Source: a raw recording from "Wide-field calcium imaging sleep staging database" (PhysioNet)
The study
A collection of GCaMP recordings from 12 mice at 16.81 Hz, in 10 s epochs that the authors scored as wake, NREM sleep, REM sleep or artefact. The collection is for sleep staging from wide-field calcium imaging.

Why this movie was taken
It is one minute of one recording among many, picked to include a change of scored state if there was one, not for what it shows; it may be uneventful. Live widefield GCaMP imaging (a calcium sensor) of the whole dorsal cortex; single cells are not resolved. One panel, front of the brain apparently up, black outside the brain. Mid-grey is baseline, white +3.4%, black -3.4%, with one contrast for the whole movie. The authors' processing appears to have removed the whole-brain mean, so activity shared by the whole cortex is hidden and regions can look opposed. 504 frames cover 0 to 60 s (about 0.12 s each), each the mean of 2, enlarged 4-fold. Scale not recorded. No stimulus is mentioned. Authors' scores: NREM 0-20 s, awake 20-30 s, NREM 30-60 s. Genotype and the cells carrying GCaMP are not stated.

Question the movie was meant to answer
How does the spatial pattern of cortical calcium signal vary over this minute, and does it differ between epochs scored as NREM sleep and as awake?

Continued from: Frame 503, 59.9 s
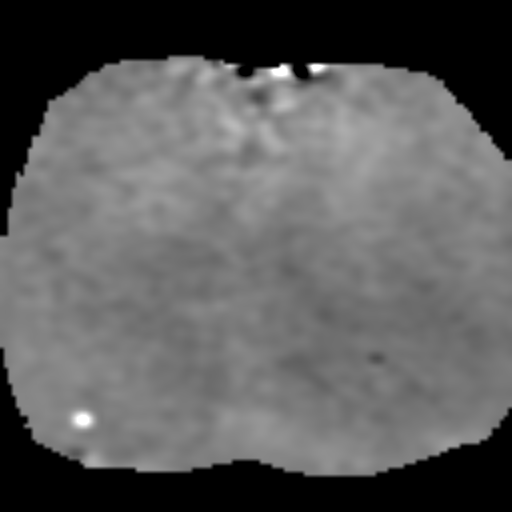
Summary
Cortical neurons fire in regional groups coupled by callosal, local and thalamic connections, and GCaMP reports their pooled calcium, here relative to the whole-brain mean. Frontal and sensorimotor populations repeatedly fell below the rest of cortex and recovered. Two lulls were deep, reaching 1% or more on both sides, at about 7-10.5 s and 49-52 s, both in scored NREM. Weaker ones came at 16.0-17.6 and 36.9-39.2 s in NREM and at 20.4-22.0 s in the awake-scored epoch, with slight parietal dips at 45.0 and 47.5 s. Most began in anterolateral cortex and reached central and then parietal cortex 1-2 s later, mainly in the hemisphere opposite the posterior spot. Frontal excesses of 0.5-0.9% appeared at 19.2, 24.8-25.8, 29.7-31.2, 39.8, 43.0, 54.2-55.9 and 58.1 s, in both states, with flat stretches between (such as 33.5-36.0 s). These swings are slower than single down states or delta waves, so they probably reflect slow changes in excitability or groups of slow waves. The 27.7-27.9 s reversal is mostly movement. Blood, movement and mean removal complicate all readings.

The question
The movie answers this partly. The spatial pattern varies within seconds, mainly as a contrast between frontal-sensorimotor and posterior cortex, roughly bilateral, as in the low at 51.1 s and the reverse at 29.7 s. It does not establish a difference between states. The two deep medial dips fell in scored NREM, but the awake epoch held a weaker lull with the same order and similar frontal excesses. Regional contrast (spatial standard deviation) averaged 0.36, 0.28, 0.21, 0.21 and 0.28% in the five NREM epochs and 0.25% in the awake one, which lies inside the NREM range. Cortex did not change abruptly at 20 or 30 s. Other recordings of this mouse also showed no consistent contrast difference. One 10 s awake epoch and removal of the mean, which hides global slow waves or arousal, prevent a firm comparison.

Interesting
1. Lulls and rises often passed from anterolateral frontal to parietal cortex in about 1-2 s, in scored NREM and in the awake epoch. Delta waves in anaesthetised mice take a similar front-to-back route but cross the cortex in about 0.16 s (PMC5648115), so a slower process, perhaps drifting excitability, may share it. I am fairly sure of the tendency opposite the posterior spot, where the lag exceeded chance. A second recording of this mouse showed it on both sides, a third less clearly, and two other mice did not. It failed at 45.0 and 57-58 s. Mean removal could shape it; phase maps without it, with electrode arrays, would test it.

2. Sensorimotor cortex rose from anterolateral to central areas at 29.5-30.1 s, beginning in awake-scored time, and a lull crossed the cortex at 20.4-22.0 s just after the score turned awake. Sleep-like activity may outlast and precede 10 s scores, the mouse may have moved, or this cycle may ignore the state. My confidence is low. EEG, EMG and video scored in finer epochs would separate these.

3. The frontal midline tended to brighten after frontal dips and darken after rises, trailing by about 0.7 s. That fits blood volume following neuronal activity, as haemoglobin trails GCaMP by about 0.65 s elsewhere (PMC5648115), better than vessels merely lacking the calcium swing. I am fairly sure of the tendency but not its cause, since it was bright during the 58.1 s burst and flickered with movement at 27.7-27.9 s. Reflectance imaging, motion tracking and GFP controls would help.

